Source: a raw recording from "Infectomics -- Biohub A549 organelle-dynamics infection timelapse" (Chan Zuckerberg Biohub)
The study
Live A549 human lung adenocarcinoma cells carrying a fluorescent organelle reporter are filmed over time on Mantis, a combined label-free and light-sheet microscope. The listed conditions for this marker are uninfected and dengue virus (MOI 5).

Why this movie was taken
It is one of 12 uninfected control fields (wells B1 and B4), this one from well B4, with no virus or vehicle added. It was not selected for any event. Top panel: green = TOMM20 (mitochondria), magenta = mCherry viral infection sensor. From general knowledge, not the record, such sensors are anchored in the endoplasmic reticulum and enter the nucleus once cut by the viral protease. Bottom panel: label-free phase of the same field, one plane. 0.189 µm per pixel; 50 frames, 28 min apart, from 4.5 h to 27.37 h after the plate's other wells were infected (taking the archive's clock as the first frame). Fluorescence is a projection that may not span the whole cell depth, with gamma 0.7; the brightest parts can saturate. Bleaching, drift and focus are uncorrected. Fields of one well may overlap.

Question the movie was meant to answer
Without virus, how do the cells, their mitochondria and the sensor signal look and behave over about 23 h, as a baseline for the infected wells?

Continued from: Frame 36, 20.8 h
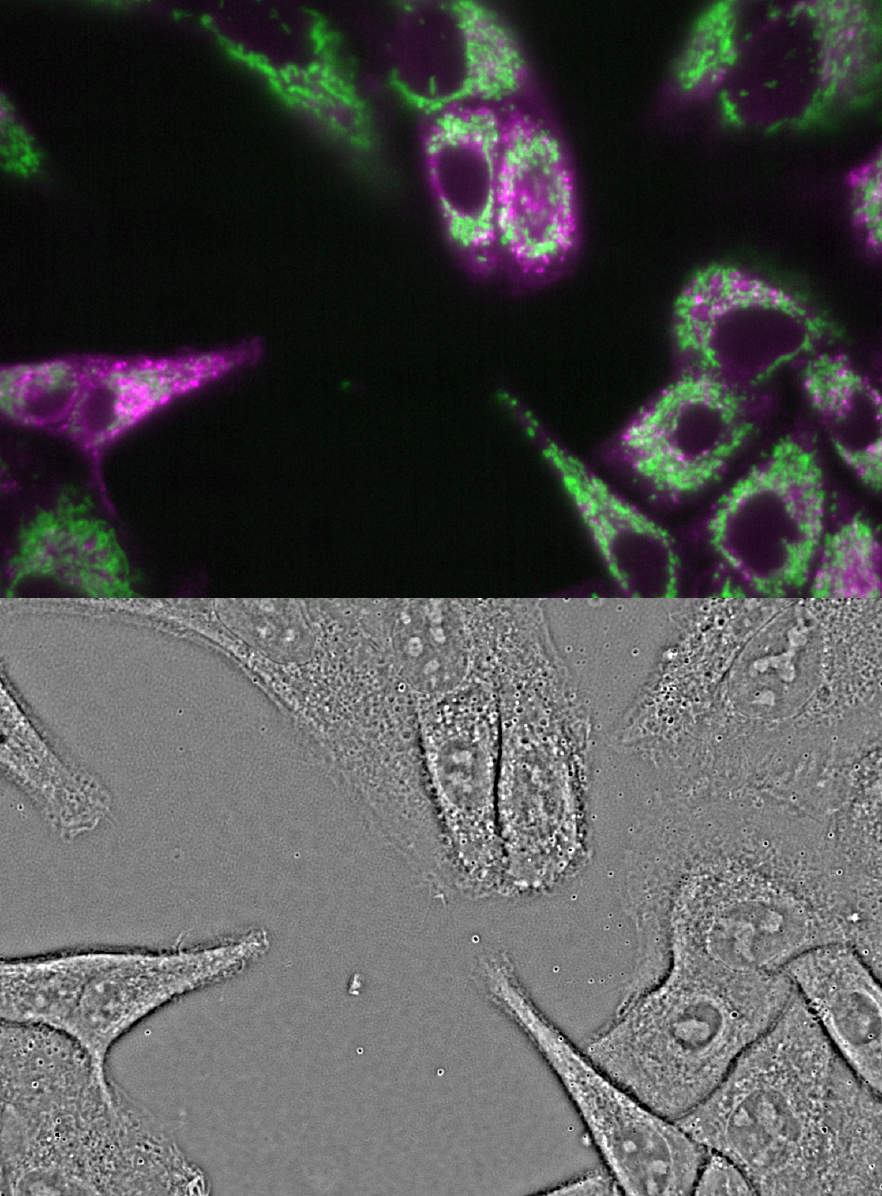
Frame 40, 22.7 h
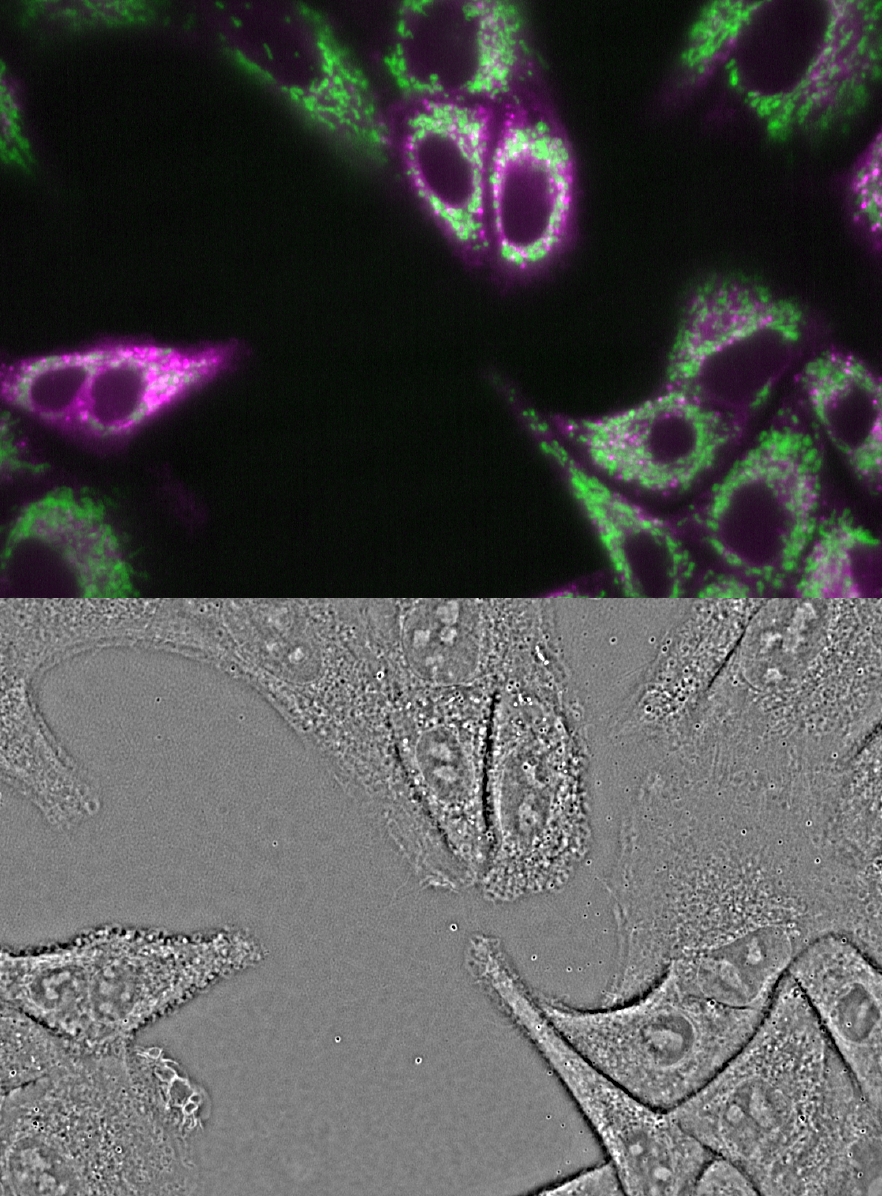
The first pair's right daughter clears the sensor from over its nucleus: the patches thin at 21.3 h and are gone by about 22.2 h, leaving a dark oval ringed by mitochondria and puncta. This reversal supports overlying cytoplasm and vesicles rather than nuclear entry.

The lower-left process persists to 21.8 h, then retracts within one interval as the body shortens and its margin blebs or ruffles, probably through adhesion release and actomyosin contraction. Two nuclei now lie close together in one outline, with sensor-bearing cytoplasm between them and no clear boundary in phase, so furrow regression into a binucleate cell is possible, although a thin border between two apposed daughters could be missed. Both nuclei remain sensor-poor.

The angular cell extends its point along the spindle daughter, and mitochondria and puncta now fill it, catching up with the edge. The flat right-hand cell spreads a thin lamella upward while its mitochondria stay on that side of its nucleus, where dim sensor persists. At upper left, the migrating cell appears to meet its spreading neighbours along a continuous concave edge.

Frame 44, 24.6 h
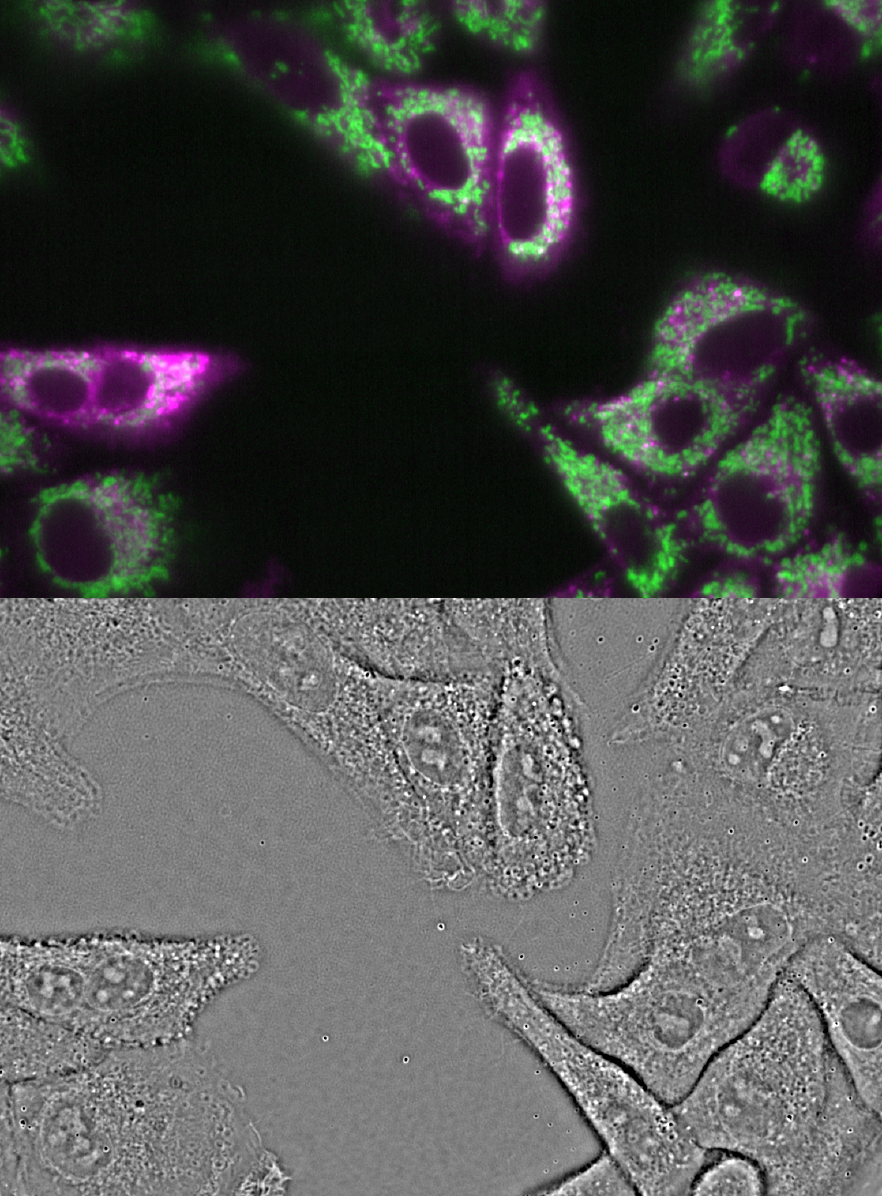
Two more cells apparently divide, so the uninfected field is still proliferating after 24 h. The upper-right cell, spread at 22.7 h, is thick and contracted by 23.2 h, with its mitochondria dispersed as separate grains. At 23.6 h two bodies are already distinct, and in the lower one mitochondria ring a small patch of sensor. By 24.1 h this flat daughter has a nucleus with nucleoli and a compact mitochondrial cluster to one side, perhaps around its centrosome. Its probable sister lies above. Dim sensor fills the daughter's nucleus well above the thin cytoplasm around it, consistent with virus-independent background re-established after mitosis.

The cell above the first pair rounds up by 24.1 h and leaves two mitochondrial groups by 24.6 h, probably daughters. The pair's left daughter widens alongside, perhaps into vacated space.

The spindle daughter's tip holds still while mitochondria repopulate its process and its nucleus moves forward, reversing the earlier retreat. The lower-left flat cell brings its nucleus forward behind a broadening lamella. The two close nuclei above it still share one outline, strengthening the binucleate reading without proving it.

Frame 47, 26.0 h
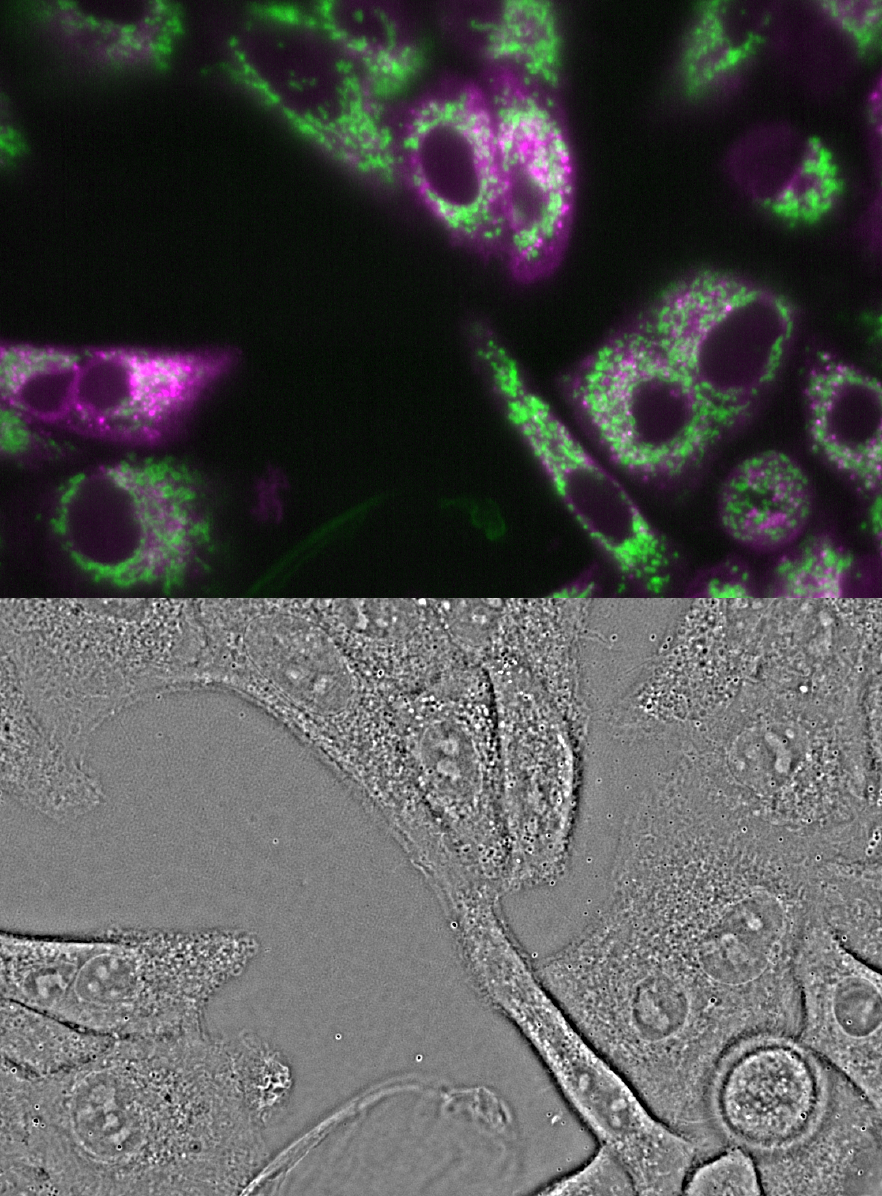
Another uninfected cell is entering mitosis. The cell below the angular cell gathers sensor-bearing material beside its nucleus from 25.0 h, most clearly at 25.5 h, possibly vesicles around its centrosome. It is still spread then, but by 26.0 h it is a sphere with separate mitochondrial grains and sensor scattered among them. The nuclear oval is gone, with only a small irregular organelle-poor centre, probably chromosomes or spindle. The dispersed sensor therefore reflects loss of the nuclear boundary, not protease cleavage.

The spindle daughter's tip meets an edge advancing from the upper cell group at about 25.0 h. Unlike the earlier contact that ended in withdrawal, this one lasts and becomes a continuous bridge, perhaps stabilised by cadherin. The angular and flat right-hand cells also close the notch between them.

The first pair's right daughter again draws mitochondria and sensor over its nucleus. This recurrence fits overlying cytoplasm and vesicles better than nuclear entry.

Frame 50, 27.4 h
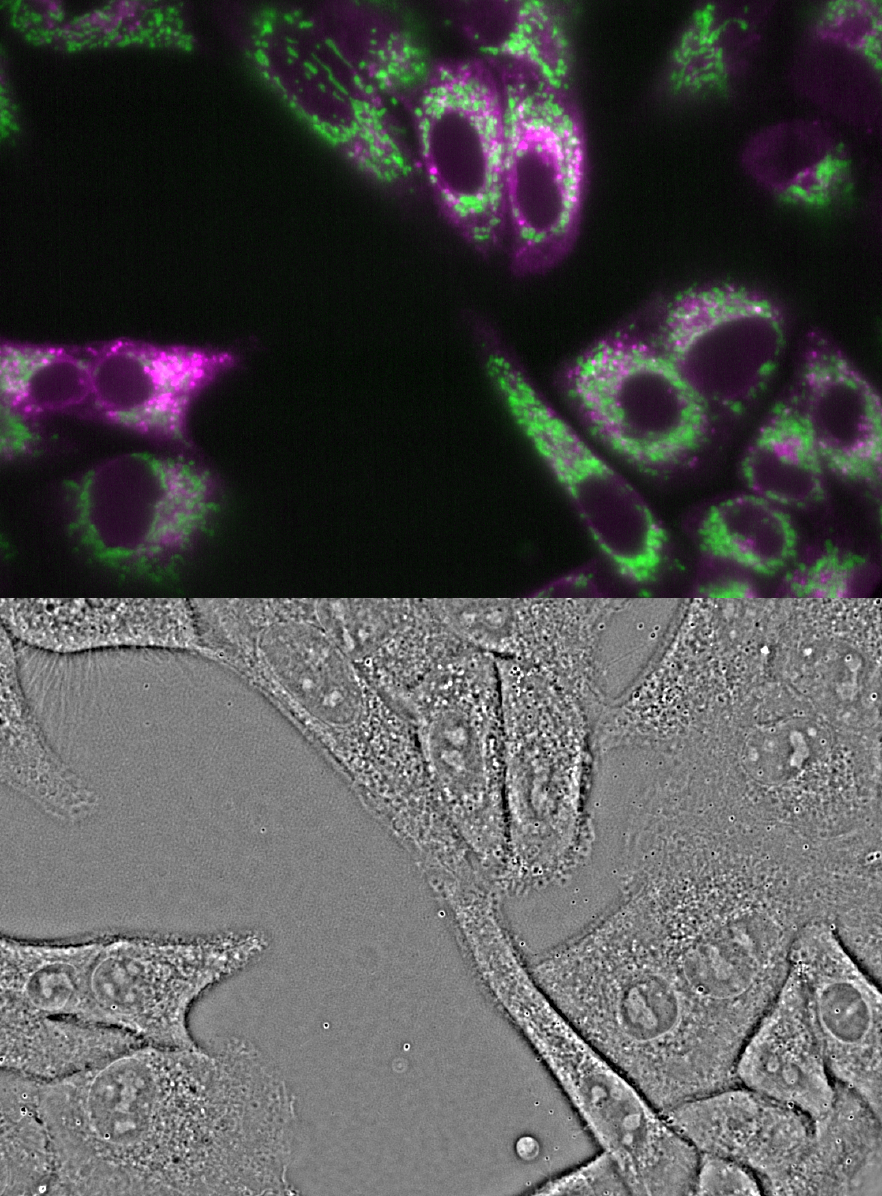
The mitotic cell completes division, and its daughters rebuild interphase organisation within an hour. By 26.4 h it has become two compact cells, each with peripheral mitochondria around a central sensor cluster. By 26.9 h both have sensor-poor nuclei with the cluster alongside, and by 27.4 h they are flattening, with nucleoli and mitochondria gathered on the cluster side. Vesicles collected around each centrosome would explain this. Sensor scattered in mitosis thus does not remain in the new nuclei.

The first pair's right daughter again clears sensor from over its nucleus, a second reversal favouring overlying cytoplasm and vesicles. Dim nuclear sensor persists in the upper-right daughter.

At upper left, a cell contracts abruptly in the last interval, leaving retraction fibres and breaking the continuous edge; detachment or early mitotic rounding are both possible. The spindle daughter's bridge holds, while the lower-left flat cell's lamella keeps broadening.

As a baseline, motility, division and transient nuclear overlap all change sensor patterns without virus.

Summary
These uninfected A549 cells stay adherent, motile and proliferative for 23 h, and their mitochondria rearrange with cell shape and division. Sparse interphase cells at 4.5 h keep mitochondria near the nucleus and ruffle, probably by Rac/Arp2/3-driven actin assembly. Mitochondria usually lag behind new protrusions, then fill them, probably along microtubules.

About seven cells apparently divide: the isolated cell (metaphase-like at 9.6 h, two daughters at 10.1 h), two lower-right cells at 11.0–12.4 h, the lower-left cell at 18.0–18.5 h, two upper cells at 23.2–24.6 h, and a right-hand cell at 26.0–26.4 h. Some are inferred from rounding and later daughters, and the lower-left one may have failed cytokinesis. Rounded cells carry separate mitochondrial grains; the last division's daughters have sensor-poor nuclei by 26.9 h.

Open substrate shrinks as cells spread and divide. The spindle daughter polarises by 13.8 h, then forms a lasting bridge with the upper group from about 25.0 h. No cell clearly dies; one contracts unexplained at 27.4 h.

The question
The movie answers this largely in qualitative terms. Cells spread and divide, and interphase mitochondria shift between perinuclear rings, one-sided clusters and axial filaments (4.5, 13.8, 18.5, 27.4 h). Sensor is mostly extranuclear, with bright puncta, but varies between cells.

Two uninfected nuclear patterns need separating. Some right-hand nuclei carry a dim, even signal that does not rise from 4.5 to 20.8 h and ends sharply at the nuclear edge, so it is probably low-level mCherry inside the nucleus. In the first pair's right daughter, patchy signal comes and goes with mitochondria over the nucleus (20.8 versus 22.7 h; 26.0 versus 27.4 h), which fits overlying cytoplasm. Sensor also scatters in mitosis (26.0 h).

For comparison, sampled nuclei in one dengue field fill evenly from about 13 h and are several-fold brighter than the dim nuclei here, whereas nuclei in a field that appears to lack the sensor show almost no such signal. Brightness alone could still mislead, since overlying material here comes within range of the dimmer infected nuclei, and another uninfected field has brighter nuclei late on. An even, lasting and bright fill is the safer sign. One field and a few sampled nuclei cannot set a threshold, and projection limits intensity comparisons.

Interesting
1. The lower-left cell rounds and pinches at 18.0–18.5 h, yet two nuclei share one apparent outline at 22.7 and 27.4 h. Furrow regression could have left a binucleate cell. Confidence is low to moderate, since a thin boundary could be missed. A membrane dye, midbody marker or photobleaching of cytosolic GFP would test this.

2. Sensor-bearing material gathers beside the nucleus before mitosis (25.5 h), scatters (26.0 h), then forms one cluster per daughter (26.4–27.4 h). These may be lysosomes or other vesicles recruited to centrosomes. The pattern is fairly certain for this cell, the identity is not. LAMP1 and pericentrin staining, plus nocodazole, would test it.

3. One contact at 18.0 h ends in withdrawal, whereas the spindle daughter's contact at about 25.0 h lasts to 27.4 h. Cadherin adhesion may override contact inhibition of locomotion. Confidence is low, with one example each. E-cadherin imaging and knockdown, scored over many contacts, would test it.

